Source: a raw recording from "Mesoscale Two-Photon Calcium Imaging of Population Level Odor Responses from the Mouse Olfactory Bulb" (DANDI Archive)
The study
The authors image the glomerular layer on the dorsal surface of both olfactory bulbs in awake, head-fixed Thy1-GCaMP6f mice on a running wheel, and ask how odours are represented across the glomeruli, during an odour and after it ends.

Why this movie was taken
It is one trial of many in a block protocol of 5 s odours, alone or in sequential pairs; it was not chosen for what it shows and may be uneventful. The mouse is female. Eugenol is given at 9.8-14.8 s and methyl salicylate at 15.8-20.9 s. The wheel record is above zero only between about 12 and 21 s. GCaMP6f brightens as calcium rises. Top: fluorescence. Bottom: change from the mean before the first odour (dark grey none, white a rise, black a fall; -19% to +63%). Three two-photon mesoscope fields are stitched; black margins were not scanned. Pixels are 5 µm. Each frame averages 6 raw frames (about 0.4 s), so faster events are blurred. The movie is smoothed, with no motion or bleaching correction, so tissue shifts can look like changes in signal. The view may be rotated or mirrored, and no structures are labelled.

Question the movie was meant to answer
Does fluorescence change around the two odour presentations, and if so where, when and for how long?

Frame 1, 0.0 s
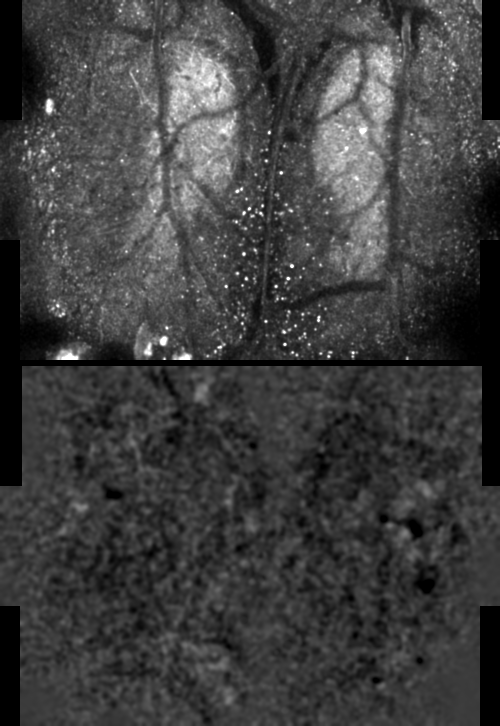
The two olfactory bulbs lie side by side, separated by the dark midline and supplied by surface vessels that show as unlabelled branching shadows. In the bulb, sensory axons carrying the same odorant receptor converge on one glomerulus, where they excite mitral and tufted cell dendrites, while local interneurons shape how strong and how long that output is. Thy1-GCaMP6 lines differ, some labelling mitral cells clearly and others showing more granule-layer signal (PMC4177405); at glomerular depth the signal probably reports mainly calcium in mitral and tufted cell dendritic tufts. The brighter neuropil in each bulb probably reflects denser labelled dendrites or a better-matched focal depth on the curved surface, not greater activity. The bright puncta near the midline could be cell bodies or autofluorescent material.

The experiment asks which glomeruli eugenol recruits, whether their activity outlasts it, and how methyl salicylate, arriving a second after eugenol ends, is represented.

For now the bulbs are at rest: no odour has been given and the wheel is not moving. Calcium is close to its pre-odour mean almost everywhere. A few patches toward the lateral side of each bulb sit below that mean. One has the form of a tuft on a thin stem, so these are probably arbors between bouts of spontaneous or breathing-linked activity, since the tissue is not shifting sideways.

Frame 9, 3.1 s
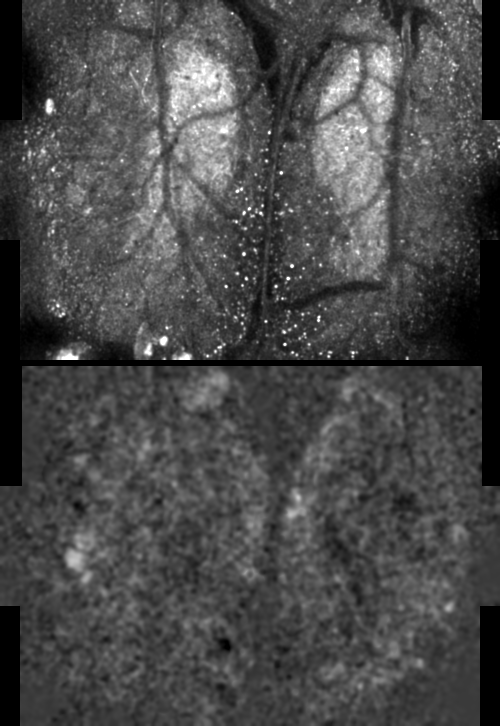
The bulbs are still without odour, but their output neurons are not silent. By 1.2 s calcium has largely recovered from a diffuse low, and until 2.7 s only isolated, short-lived patches flicker, among them a lateral glomerulus-sized spot in one bulb that rises by about 30% at 1.2 s and is gone by the next frame.

At 3.1 s a wider rise appears: a glomerulus-sized cluster brightens on the lateral side of the other bulb by about 35%, also visible in the raw fluorescence, with a broader patch at one end of that bulb and bands along both medial margins. The lateral site was below its mean at 0.4 s, so the same tuft region swings both ways. This supports the earlier idea that low patches reflect fluctuating spontaneous drive.

A sniff is a plausible trigger, since airflow can excite olfactory sensory neurons without added odour, but breathing is not shown. The medial bands are less certain, because a small depth shift would brighten the curved edges of both bulbs together. One frame cannot show how long either change lasts.

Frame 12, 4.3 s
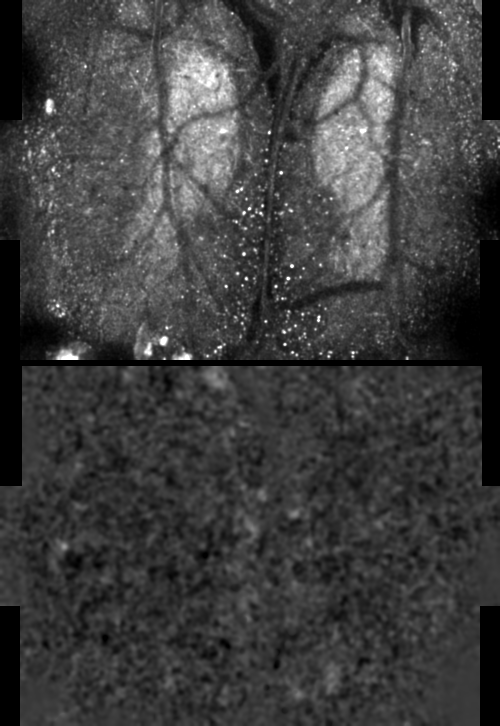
The mitral and tufted cell tufts that became active near 3.1 s quieten again, so this was a brief spontaneous episode, well before eugenol. The lateral cluster stays raised at 3.5 s, weakens by 3.9 s and is nearly back to its mean at 4.3 s. The patch at the end of the same bulb shrinks over the same second. GCaMP6f usually decays within a few hundred milliseconds, so the drive probably lasted beyond one short burst, perhaps across several sniffs.

The sites are not synchronous: in the opposite bulb, a glomerulus-sized patch near the midline is faint at 3.5 s, peaks at 3.9 s while the lateral cluster is fading, and has gone by 4.3 s. Such independent timing suggests local glomerular drive more than one whole-field shift.

By 4.3 s both bulbs are diffusely slightly below their mean and the medial bands have mostly faded. Lower shared drive could explain this, but so could a small focal change.

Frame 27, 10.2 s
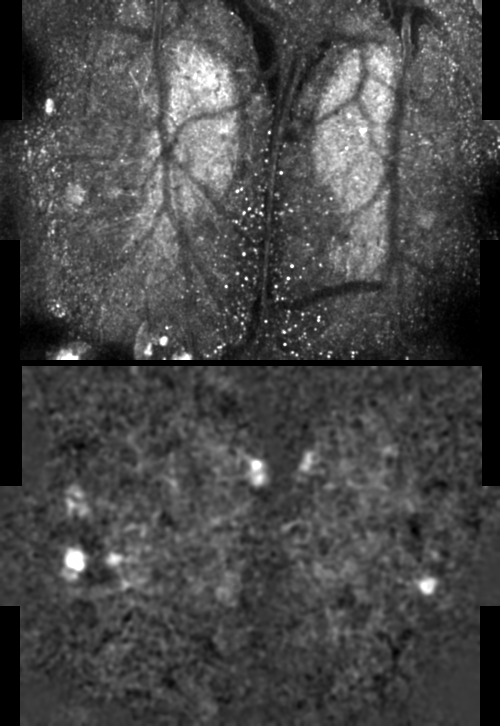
Eugenol has probably begun to recruit its glomeruli. At 10.2 s, about 0.4 s after onset, calcium rises in a few discrete, glomerulus-sized tufts while most of the bulb stays near its mean. The strongest is lateral in one bulb, with weaker neighbours, and a single lateral spot lights up in the other; both are visible in raw fluorescence. A second pair flanks the midline. This rough mirror arrangement fits matching glomeruli of the same receptor type in each bulb, driven by odour reaching both nostrils. The wheel is still at zero, so running is an unlikely cause, and tissue shift would hardly produce such compact, paired spots.

One frame cannot prove an odour response: at 6.3 s, without odour, one patch at the end of a bulb brightened about as strongly, with weaker lateral patches, and had gone by 7.1 s. That event had no clear counterpart opposite. Both bulbs also brighten faintly and diffusely now, from shared drive or a focal change.

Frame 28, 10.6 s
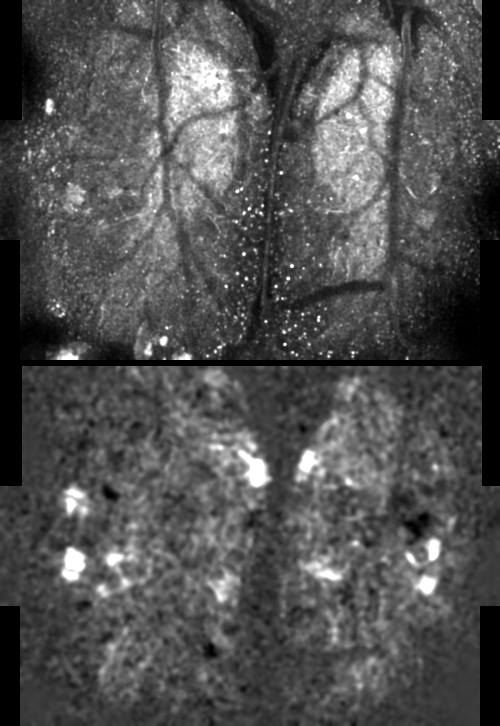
Eugenol's glomerular response is building and recruiting more sites. The tufts that lit at 10.2 s stay active, and most strengthen and broaden by 10.6 s, including the pair flanking the midline and the lateral sites in both bulbs. Holding through a second frame, in both bulbs, makes odour drive more convincing. New patches join them: one farther along the medial side of each bulb, and two beside the first lateral spot in one bulb. Later recruitment could reflect rising odour concentration or a further sniff reaching less sensitive receptors, with mitral and tufted cells summing the input. The strongest lateral tuft overlaps the cluster that flickered at 3.1 s, so eugenol is driving a glomerulus that was already spontaneously active.

Thin curved processes light up in raw fluorescence beside the new lateral spots and are probably labelled dendrites feeding an active tuft: the tissue has not moved sideways, and the midline puncta keep their brightness, which argues against a large depth shift. Near that cluster a dark patch marks the place where a tuft on a stem was brightly active at 7.9 s. That cell is now below its mean, either because its spontaneous burst has passed or because interneurons inhibit it.

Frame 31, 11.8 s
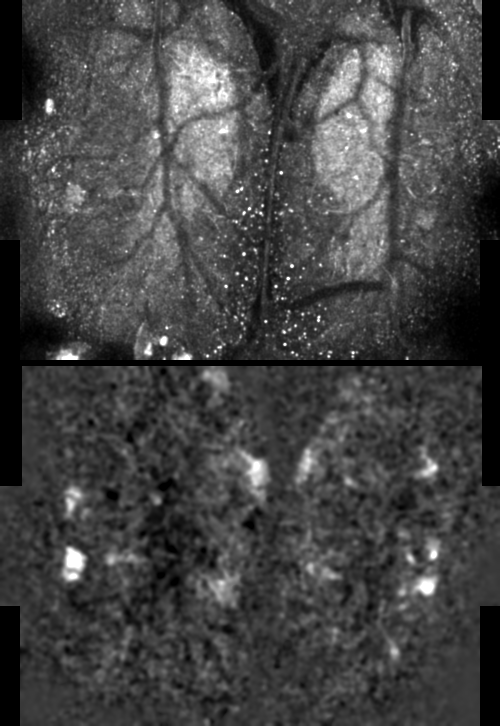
Eugenol's response is sorting into sustained and fading glomeruli while the odour is still on. The strongest lateral tuft in one bulb stays bright through 11.8 s, and the main lateral spot in the other holds with modest weakening. The pair flanking the midline fades, more so in one bulb, as do the more distant medial patches. A patch at one end of a bulb peaks at 11.0 s and then declines, whereas a new lateral spot in the opposite bulb emerges at 11.4 s and strengthens by 11.8 s. Receptor adaptation or interneuron inhibition could shorten some responses, while slower input recruits others.

The dark patch beside the lateral cluster largely clears by 11.4 s, so any inhibition there has been brief. The diffuse rise has also gone, and a broad low appears around a large vessel in one bulb as vessel shadows sharpen. The field has not slid sideways, so early dilation of the vessel, whose blood absorbs light, is at least as likely as a small depth shift. Neither easily explains neighbouring spots following different time courses.

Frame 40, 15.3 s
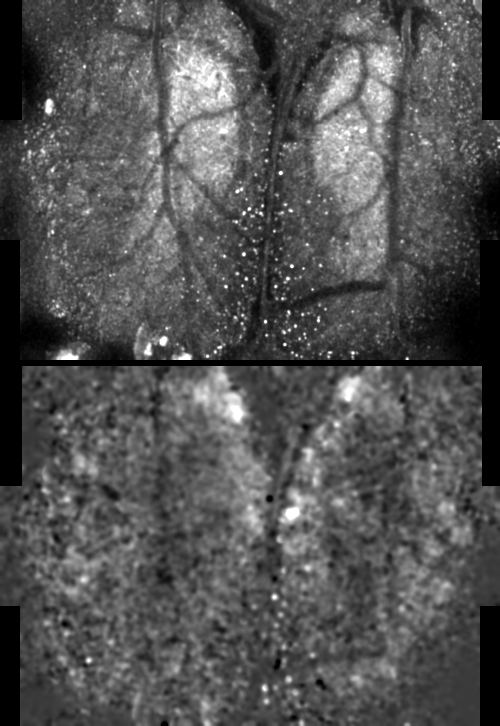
Eugenol's glomerular response lasts almost as long as the odour and then ends. The main lateral tufts and the pair flanking the midline are still near full strength at 13.7 s. At 14.1 s nearly all sites drop together, to about half on average, then rebound at 14.5 s, while one lateral spot barely dips. A loss and recovery this fast and this shared fits a weak or missed sniff better than receptor adaptation. With odour off at 14.8 s the response halves at 14.9 s and is mostly gone at 15.3 s, as receptor drive clears. Running is under way. Large vessel shadows widen by some 10 to 15 µm between 12.6 and 13.4 s while the field stays in place, so dilation, from running or from odour-evoked activity, is likely.

At 15.3 s, between odours, patches brighten at one end of both bulbs' medial edges, and a compact spot lights beside the midline in one. Awake mice tend to sniff more deeply at odour offset (PMC3610170), and off-responses in different glomeruli are possible. Midline puncta have been slightly brighter since 14.5 s, however, so a small depth shift probably adds to the diffuse rise.

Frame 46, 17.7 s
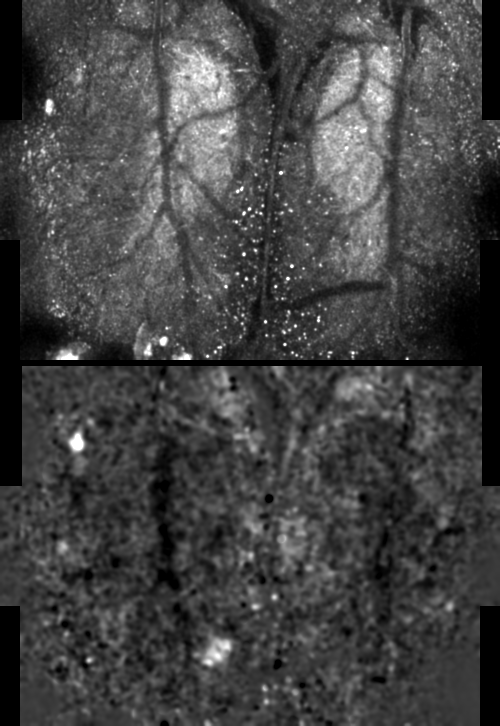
Methyl salicylate appears to recruit its own sparse set of glomeruli. In one bulb, a tuft near the midline is faint at 16.1 s, about 0.3 s after onset, and strong by 16.5 s, when a compact lateral tuft also lights. Both persist through 17.7 s. The medial one weakens slightly before spreading, perhaps as a neighbouring glomerulus joins. Their onset, size and persistence favour receptor-driven mitral and tufted cell activity, and neither site responded to eugenol. Neither has a clear mirror partner, possibly because matching glomeruli are out of focus or unequally driven.

The spot beside the midline gains a partner opposite at 15.7 s. Both are at their strongest from 15.3 to 16.1 s and then wane, but not together: one drops at 16.5 s and flickers back at 16.9 to 17.3 s while the other fades steadily. They began before methyl salicylate, so it did not trigger them. A brief eugenol off-response or deeper sniffing remains possible. Both medial margins brighten and fade together while midline puncta stay slightly brighter until 16.9 s, so a small depth shift probably contributes. Large vessel shadows widen again at 17.7 s, as dilation would produce.

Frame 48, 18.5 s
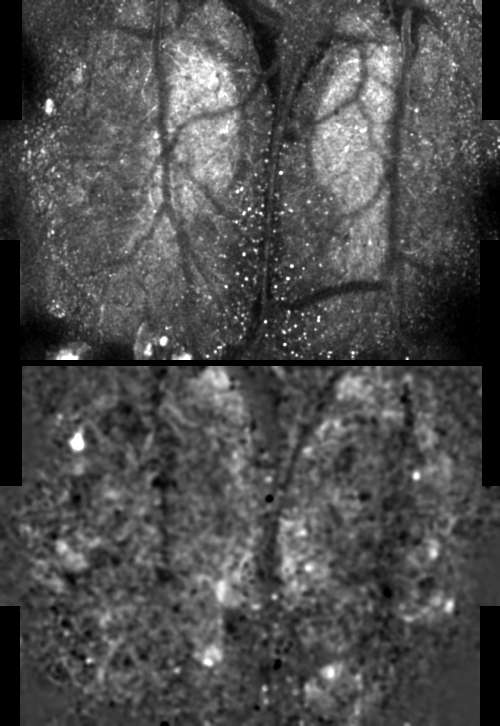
Methyl salicylate's most dependable response is still the main lateral tuft, where mitral and tufted cell calcium stays high through 18.5 s. The tuft near the midline in the same bulb becomes compact at 18.1 s, then weakens and shrinks while the odour is still on, perhaps through receptor adaptation or interneuron inhibition. At roughly its mirror position in the opposite bulb, a patch sharpens by 18.5 s, but that place also brightened at 15.7 s, before this odour, so it is a poor candidate partner.

Eugenol's glomeruli are not silent either. Its strongest lateral tuft flares to about 50% at 18.1 s, in raw fluorescence too, and halves by 18.5 s, and its medial site in the same bulb lights at 18.5 s. Such brief flares fit single strong sniffs acting on glomeruli that respond easily, perhaps helped by residual eugenol, rather than selective recruitment by methyl salicylate. Patches flanking the midline and at one end of both bulbs also peak at 18.1 s and resemble the changes between odours. A straight edge borders the medial site at 18.5 s; its origin is unclear, so the extent of that patch is uncertain.

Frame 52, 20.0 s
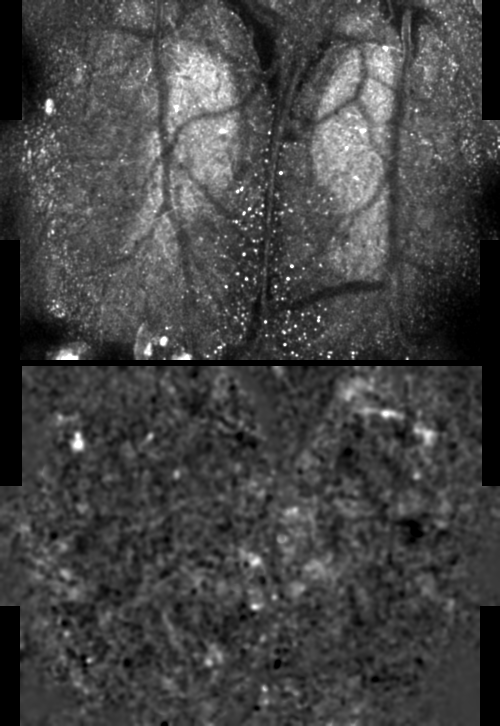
Methyl salicylate's response is narrowing to one persistent glomerulus while the odour is still on. Mitral and tufted cell calcium in the main lateral tuft dips slightly at 18.9 s, recovers by 19.2 s and stays high at 20.0 s, about 3.5 s after it lit. Such persistence suggests continuing receptor drive, with weak adaptation. The tuft near the midline in the same bulb falters at 18.9 s, rebounds at 19.2 s and is faint by 20.0 s. Dipping together, then recovering together, suggests a shared weak sniff. The possible mirror partner has largely gone by 20.0 s, so it was brief and remains doubtful.

Patches at one end of both bulbs brighten together at 19.2 to 19.6 s, then fade, mostly in one bulb. A shared sniff could do this, but so could a depth shift, since both medial edges brighten with them. By 20.0 s a thin streak and a neighbouring spot appear near vessels in the opposite bulb. The tissue has barely shifted, so this is more likely a single neuron's process becoming active. The dark patch beside that bulb's large lateral vessel has the shape of the tuft and stem that was active at 7.9 s, so it marks that cell quieter than before odour, resting or inhibited, rather than displaced tissue.

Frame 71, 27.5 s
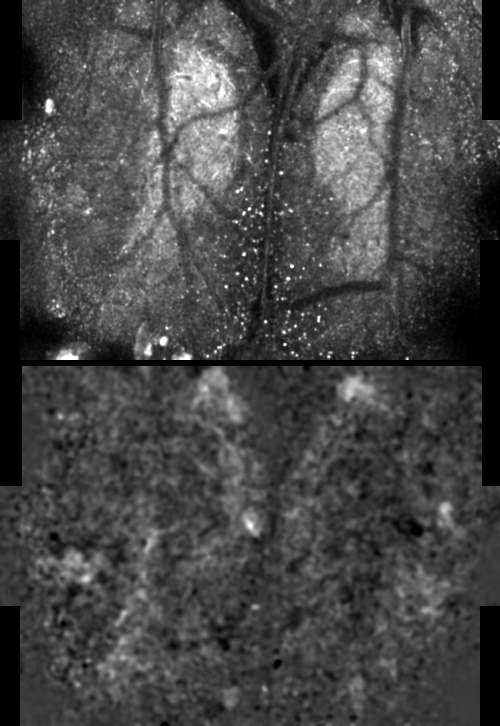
Methyl salicylate's most dependable response ends with the odour, and eugenol's glomeruli then briefly light again. The main lateral tuft is still raised at 21.2 s, about 0.3 s after offset, and gone by 21.6 s; the tuft near the midline rebounds at 20.8 s and is gone by 21.2 s. Receptor drive probably fell as odour cleared, with residual odour and GCaMP6f decay covering the short lag. Neither relights by 27.5 s.

From 21.6 to 22.8 s several sites that eugenol recruited rise in turn: its strongest lateral tuft first, then a second lateral tuft, a medial site and the main lateral spot opposite. Most have gone by 23.6 s. Deeper sniffs are common at odour offset in awake mice (PMC3610170) and could drive easily excited glomeruli; an off-response or residual eugenol could also do this. The stemmed tuft near the lateral vessel stays below its mean until about 24.4 s, so activity is not rising everywhere.

The main lateral spot flickers at 25.1 to 25.9 s and one bulb's end at 26.3 s. At 27.5 s the ends of both bulbs brighten with a lateral cluster and a spot beside the midline. As before eugenol, spontaneous or sniff-linked drive is plausible, though a slight depth shift may brighten the medial edges.

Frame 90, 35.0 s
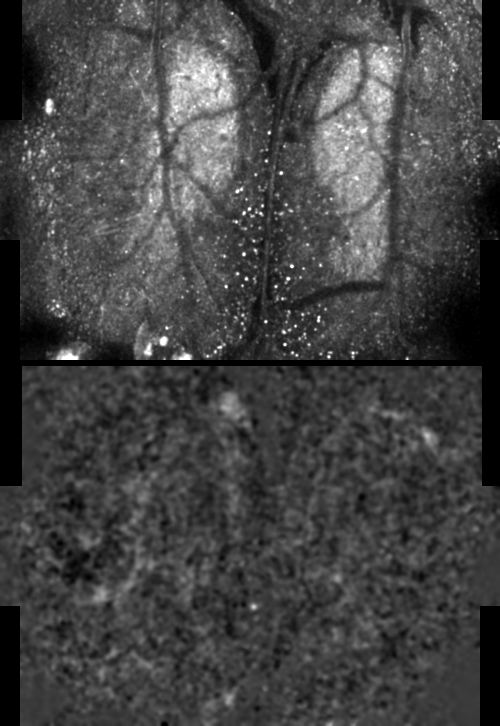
One site beside the midline bursts repeatedly while much of both bulbs quietens. It is modest at 27.5 s, strong at 28.7 s, silent at 29.5 s, strong again at 29.9 s, weak by 31.4 s, raised at 32.2 s, near its mean at 33.8 s and strong once more at 34.2 s. In raw fluorescence it is a small curved, branched structure, so a single bursting neuron is likelier than a whole glomerulus. No matching site lights opposite, and the first strong burst comes eight seconds after methyl salicylate, so one trial cannot separate a delayed after-response from spontaneous activity.

Other output neurons also fire briefly. Eugenol's main lateral spot in one bulb rises at 28.3 s and at 34.6 s, and methyl salicylate's lateral tuft relights for about one frame at 31.0 s, too briefly to count as a sustained after-response. At 33.4 to 34.2 s, paired curved processes beside the lateral vessel brighten; they were lit at 10.6 s too, so they are probably dendrites of a recurrently active cell. Eugenol's strongest lateral tuft is below its mean at about 30 to 31 s, a quiet spell or post-odour suppression. By 35.0 s one bulb's end brightens again, as it did before any odour, so it is probably not odour memory.

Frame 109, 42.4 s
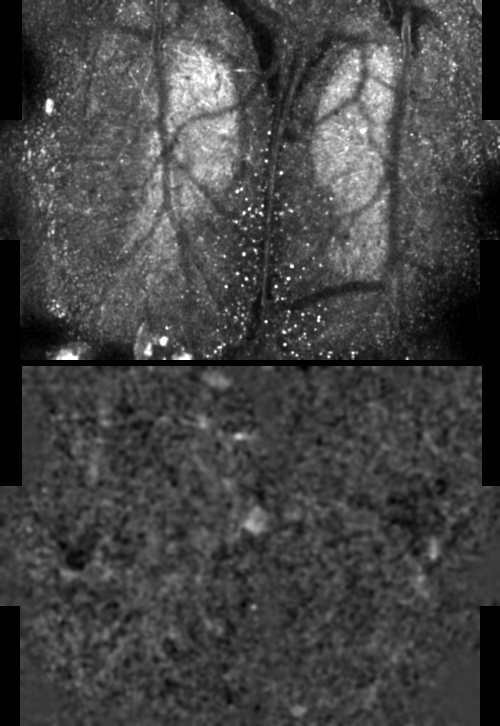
Between about 14 and 21 s after methyl salicylate ended, the bulbs' output neurons show brief, scattered activity rather than a sustained odour response. A spot at one end of a bulb lights at 35.3 to 35.7 s, then a strong tuft at that bulb's other end peaks at 36.1 to 36.5 s. A neighbouring site, raised at 35.0 s, brightens again at 40.1 s and fades by 41.2 s, so adjacent glomeruli probably fluctuate separately. Paired curved processes beside the opposite bulb's lateral vessel light again at 39.3 to 39.7 s, as they did at 33.8 s.

A pair of sites flanks the midline at 36.5 to 36.9 s, strong on one side and weak on the other, and lights again more evenly at 40.1 s, largely vanishing by 41.2 s. It lies well apart from the pair eugenol recruited. A strong sniff or a trace of room odour could excite matching glomeruli. Mirror pairing alone is therefore weak evidence for odour; timing and persistence matter more.

By 42.4 s the solitary spot beside the midline that burst from 28.7 to 34.2 s is active again, still without a partner. The field has not moved sideways, so the thin traces at 41.2 and 42.4 s are probably neurites, though a slight depth change cannot be excluded.

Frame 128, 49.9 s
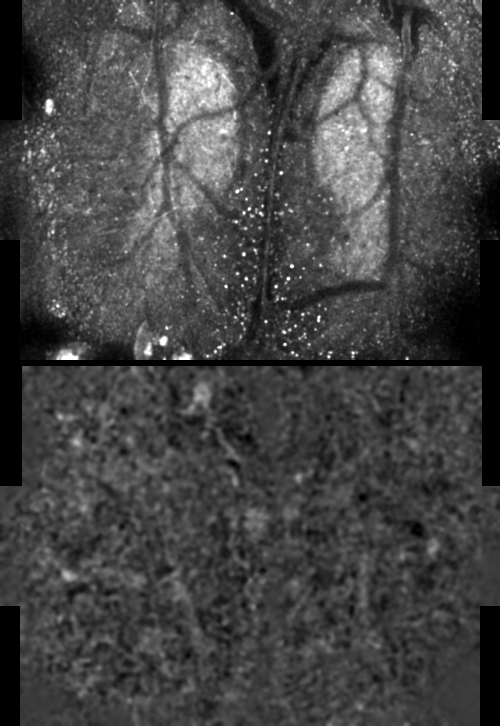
The bulbs' output neurons produce a brief, widespread burst of activity about 27 s after methyl salicylate ended, with the wheel still. Before it, lateral patches in both bulbs are raised at 43.6 s, then lateral sites dip below their mean at 44.8 to 46.3 s. The burst starts beside the midline at 47.1 s. At 47.5 s calcium rises strongly at one bulb's end, at spots flanking the midline and in the lateral tuft that eugenol had driven most strongly, dark a moment earlier; lateral processes in the opposite bulb join at 47.9 to 48.3 s. By 48.7 s nearly all of this has gone.

A strong sniff or a trace of room odour could drive so many glomeruli together, and the preceding lows may be a lull in that drive. Both medial margins brighten too, so a depth shift may add to it, although the opposite lateral low persists, so a uniform change is not enough. The pair flanking the midline is the one that lit between the odours at 15.3 to 16.1 s. Its return here, with no odour, makes it a poor candidate for a eugenol off-response.

By 49.9 s only modest patches remain, with no sustained after-response.

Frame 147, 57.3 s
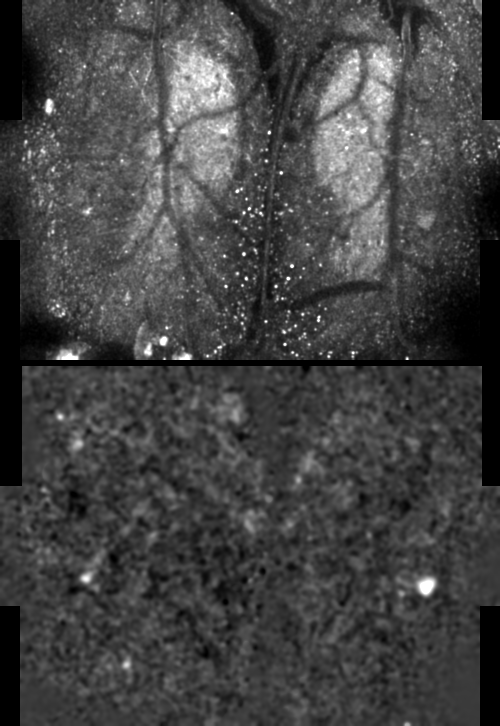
Glomeruli that eugenol had recruited become active together again more than 30 s after both odours ended. Two lateral patches in one bulb build from 50.3 to 50.7 s, and at 51.1 to 51.5 s they are joined by the medial sites in both bulbs and, weakly, the main lateral spot opposite, which together resemble the eugenol pattern without its strong midline pair. All are fading by 52.2 s, when the other bulb's end is active and that midline pair lights faintly, as it does again at 54.2 s. A shared sniff, a trace of room odour or common spontaneous drive could do this; awake glomeruli have strong, glomerulus-specific background activity (PMC13116878). After a lull at 53.4 s, the tuft that had flashed at 6.3 s, at one bulb's end, peaks at 55.0 s and fades through 57.3 s.

Eugenol's main lateral spot is dark at 52.2 to 53.4 s, active again at 55.0 s and strong at 57.3 s, also in raw fluorescence. Because its neighbours do not follow, local drive explains this better than a field-wide shift. Its lows probably mark quiet spells measured against a mean that included spontaneous activity, so inhibition need not be invoked. None of this shows a sustained after-response.

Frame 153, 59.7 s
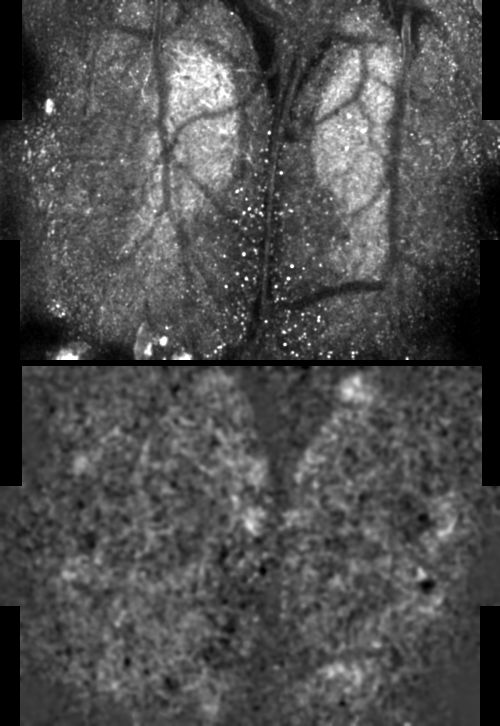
The bulbs' output neurons pass through a lull and then another widespread rise, still with no sustained odour response. Eugenol's main lateral spot and its smaller possible partner both vanish by 57.7 s, within one frame. GCaMP6f can decay that fast after a single burst (half-decay 140 ms in one Thy1 line, PMC4177405), and the tissue has not shifted sideways, so a brief shared sniff fits.

Calcium is diffusely low at 58.1 to 58.5 s, most clearly at one bulb's end. A lateral cluster in that bulb brightens at 58.9 s, eugenol's pair flanking the midline rises by 59.3 s, and by 59.7 s the opposite bulb's end and both medial margins are raised. Renewed sniff-linked drive could recruit these sites, since each sniff can raise calcium slightly across many glomeruli even without odour (PMC3610170). Fine processes become clearer in the neuropil and the background rises almost everywhere, so a slight depth shift may contribute. The former lateral spot is now below its mean beside a bright spot; with no local displacement, this is more likely a quiet glomerulus next to an active neurite, though inhibition is possible.

